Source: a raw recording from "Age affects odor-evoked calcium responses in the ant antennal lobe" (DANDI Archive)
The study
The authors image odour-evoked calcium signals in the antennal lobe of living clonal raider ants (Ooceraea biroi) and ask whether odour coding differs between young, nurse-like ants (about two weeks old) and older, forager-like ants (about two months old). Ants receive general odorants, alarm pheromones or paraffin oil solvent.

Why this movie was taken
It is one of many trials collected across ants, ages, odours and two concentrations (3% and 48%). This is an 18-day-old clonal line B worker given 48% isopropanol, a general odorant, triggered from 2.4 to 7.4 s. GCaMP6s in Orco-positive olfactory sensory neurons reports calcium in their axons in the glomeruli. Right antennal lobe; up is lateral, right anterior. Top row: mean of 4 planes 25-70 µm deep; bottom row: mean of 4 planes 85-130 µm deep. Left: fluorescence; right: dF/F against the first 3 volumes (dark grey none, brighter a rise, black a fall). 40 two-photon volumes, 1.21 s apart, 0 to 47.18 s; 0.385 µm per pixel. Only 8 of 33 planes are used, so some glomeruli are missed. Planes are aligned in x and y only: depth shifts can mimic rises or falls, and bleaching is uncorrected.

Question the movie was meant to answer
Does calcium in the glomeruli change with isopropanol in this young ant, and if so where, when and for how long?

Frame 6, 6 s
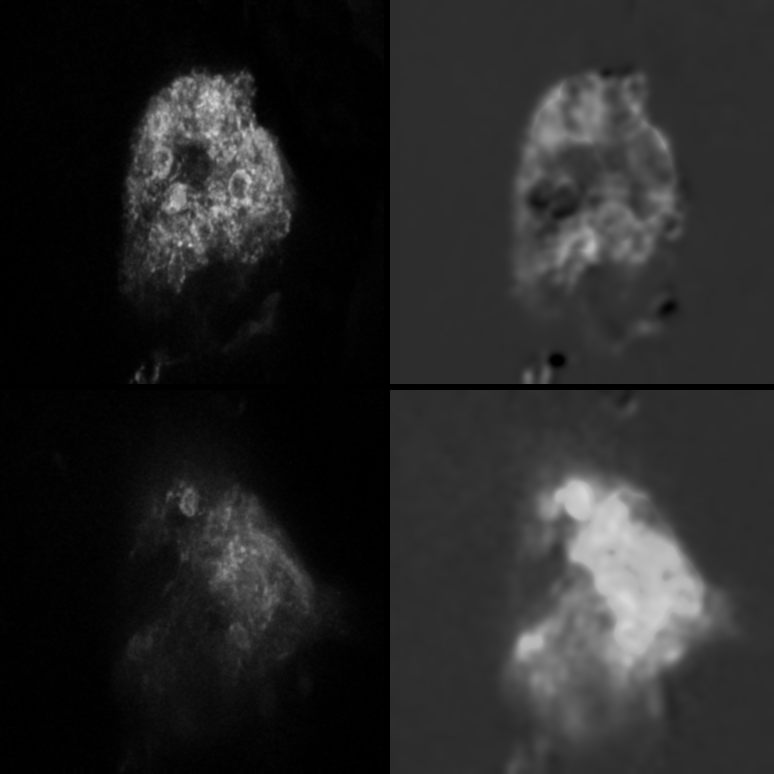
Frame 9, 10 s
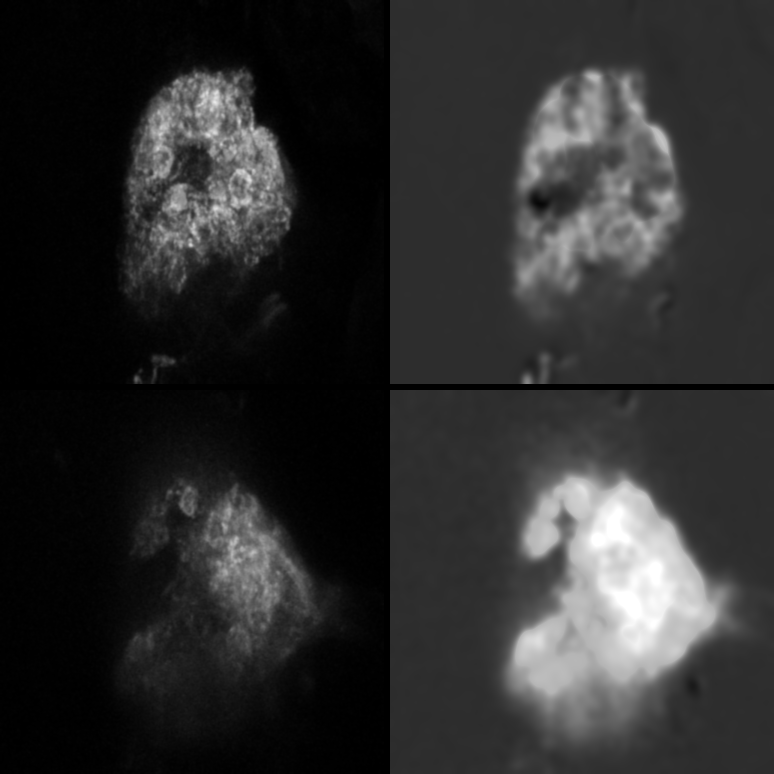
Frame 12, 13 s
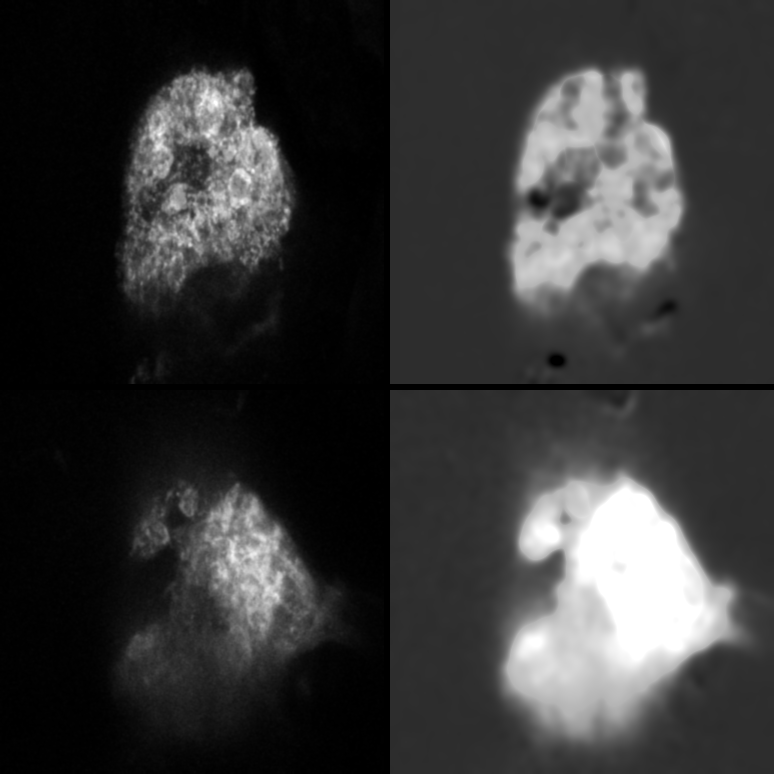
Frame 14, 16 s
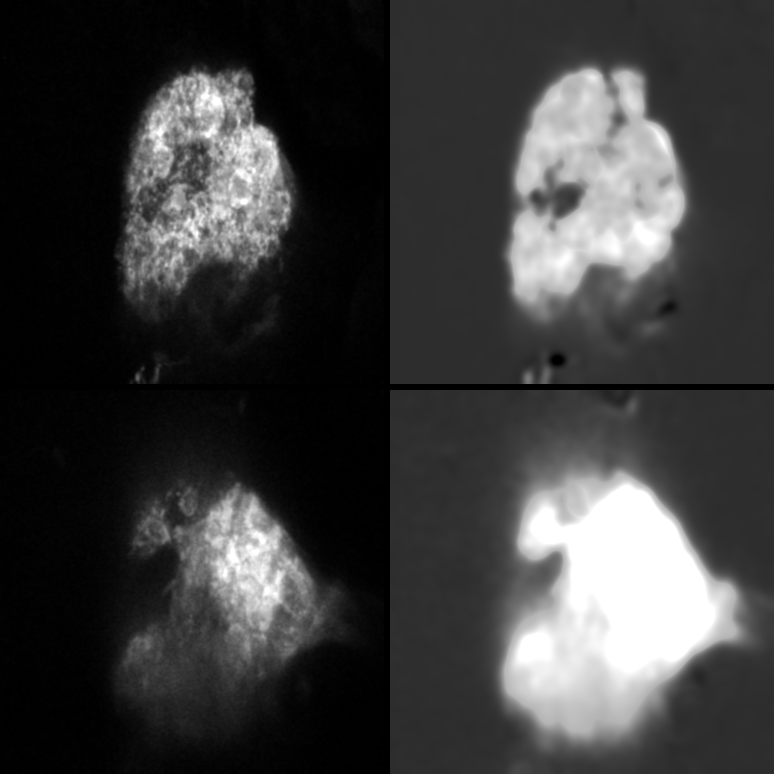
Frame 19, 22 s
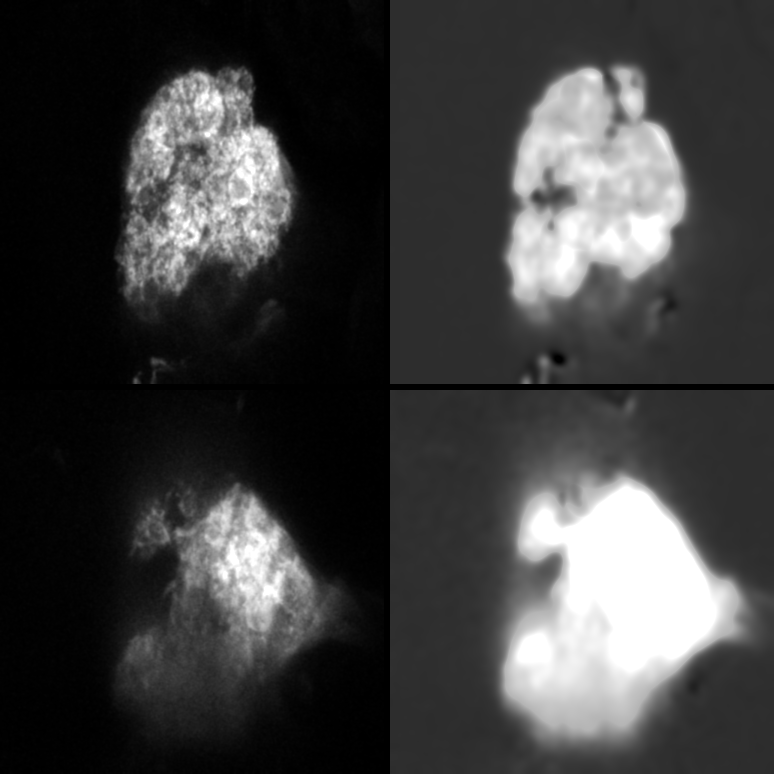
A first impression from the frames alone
A lobe-wide calcium rise keeps building for about ten seconds after the pulse, then plateaus and decays at both depths together. Seen: broad dF/F begins at 4.8 s, grows past the nominal 7.4 s offset, plateaus from about 18 s, and falls at both depths from about 24 s. The early part, up to about 12 s, occurs while the shallow resting pattern is preserved. Established: each receptor type normally feeds its own glomerulus, so a general odour would be expected to give a selective pattern, and sensor decay alone should not hold a signal this long. Inference: a shared, slow time course over most glomeruli looks like a second process on top of receptor-specific input. Candidates are lingering concentrated vapour, direct alcohol action on the axons, extracellular potassium build-up, or a spreading-depolarisation-like event in the neuropil. The notes report that two other young ants differed greatly in this component, which might suit a threshold phenomenon more than graded coding.

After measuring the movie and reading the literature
One ant's smell response surges a second time
In one recording of one young ant, the smell centre's response to a five-second puff of strong isopropanol slowed and then surged again about four seconds after the puff ended, almost everywhere in the upper layers sampled; this was not seen in the three other isopropanol recordings opened, one of them from the same ant.

What is missing comes first: no movie here records odour at the antenna, field potential or potassium, so the cause is untested. Each slab also averages four planes 15 um apart; glomeruli joining at different depths could look like one shared rise.

What is seen: receptor axons in this young ant's antennal lobe respond to isopropanol with a rise that long outlasts the puff. Shallow signal peaks at +149% at 19.4 s, deep at +570% at 18.2 s, and both halve by 35.1 s. The first reader's description holds, with a correction: the rise slows and then surges again from 10.9-12.1 s. The surge is present in 88 of 94 shallow and 48 of 71 deep blocks, and in none of the blocks of the three other isopropanol movies. It is therefore one movie of four, in one ant of three.

Up to 10.9 s the shallow response is the early glomerular pattern growing in size. Then an offset unrelated to that pattern appears (0.03 to 0.67), which survives smoothing, restriction to flat tissue and non-rigid registration. In the deep slab, where the rise is largest, this offset depends on analysis choices and is not claimed. Tissue does shift, but cannot create a 3.3-fold total gain brighter than nearly all baseline tissue.

The same ant's other isopropanol trial had a matching early pattern (0.82 shallow, 0.72 deep) and modestly smaller early gains, yet a 4.5-fold lower deep maximum and no surge. Another ant had a large, smooth broad rise; a third almost none.

I favour prolonged or uneven delivery of concentrated vapour recruiting more receptor types (about 55%): pattern-specific gain keeps growing through the surge, and the surge's pattern resembles the later response of the same ant's ordinary trial (0.46 and 0.61). Against it, a washout tail should not surge, and the surge hardly resembles that trial's early map (0.23 and 0.01). A shared threshold process is possible (about 18%). Electrical coupling is supported in carpenter ant sensilla. A spreading-depolarisation wave is unlikely: no clear front, and about 1 s of spread where the locust speed predicts about 2.4 s.

The nearest paper is the source itself, which reports that 48% isopropanol frequently gives very broad responses in young ants and probably plots slow time courses in six glomeruli (figure not seen). Prolonged receptor responses are known in flies. What is left as new is small: a second surge in one trial that the same ant did not repeat. Checking all trials, plane by plane and against trial order, would decide whether it is biology or delivery.

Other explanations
1. Shared threshold process after receptor-specific input (extracellular potassium build-up or electrical coupling), about 18%. For: the shallow offset (0.03 to about 0.7), absent in the same ant's other trial (-0.03 to -0.12) and in rec_16039774. Against: not established in the deep slab, where the rise is largest; 0 of 3 other isopropanol movies surge late; an offset is also expected if other glomeruli are recruited, because each slab averages 4 planes over 45 um.

2. Classical spreading depolarisation, about 3%. Against: late half-rise spans 13.3-14.4 s (5-95%) over about 73 um in the deep slab; spatial gradient explains only 2-3% of variance at either depth, while 1.8 mm/min in locust predicts about 2.4 s. A shallow gradient was nominally non-random (permutation p 0.01, ignoring autocorrelation), so a fast front is not fully excluded at 1.21 s sampling.

3. Direct alcohol action on axons or indicator, about 9%. For: isopropanol only. Against: starts within about 2.4 s with a pattern; not repeated in the same ant at the same dose.

4. Displacement alone, about 2%: contradicted by brightness and registration. As a contributor to late maps and tail: likely.

5. GCaMP nonlinearity alone, about 4%: would stretch contrast, not lift the least-responsive tenth of shallow pixels from 0.02 to 0.67.

6. Other (synaptic network, arousal or movement), about 9%.

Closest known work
Nearest: PMC11265976 (opened; source), same data, broad 48% isopropanol responses in young ants. Left as new: only the two-stage time course and its failure to repeat in the same ant, in one movie.

PMC5960692 (opened in part): fly receptor-axon calcium often outlasts odour, with near-rectangular pulses verified by photoionisation detector; most glomeruli back to baseline within 20 s; post-odour patterns odour-specific.

PMC4735300 (opened in part): a fly receptor tonically active for up to about 220 s after an odour; receptor-specific.

PMC9940637 (opened in part): carpenter ant receptor neurons in one basiconic sensillum fire in synchrony, reduced by a gap-junction blocker; no lobe imaging.

PMC5579280 (opened in part): locust spreading depolarisation, about 1.8 mm/min, chill-induced, electrical.

PMC13733831 (abstract only): synchronous receptor-neuron events in ant pupae; developmental.

PMC10334690, tried from memory as the earlier ant imaging paper, was not in the open collection, so an earlier mention cannot be excluded.

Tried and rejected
- Travelling wave: no consistent front.
- Bleaching, clipping: rejected. A bottom-left bright spot meant as a gain control flickered with motion (40-72 raw units) and was unusable.
- Displacement as sole cause: rejected. The registration moved tissue by only about 1 px on average and cannot correct depth.
- Plain early-quintile regression suggested an offset; replaced by the noise-corrected estimate.
- Deep-slab shared offset: withdrawn as a claim.
- The first reader's all-or-none idea: not testable with four movies from three ants. rec_16042645 has a shared offset from about 6-8 s but its early-map reliability is low in the deep slab (0.44), and its large rise is smooth by the block test.
- Trial order of the same-ant recordings is not in the record shown.

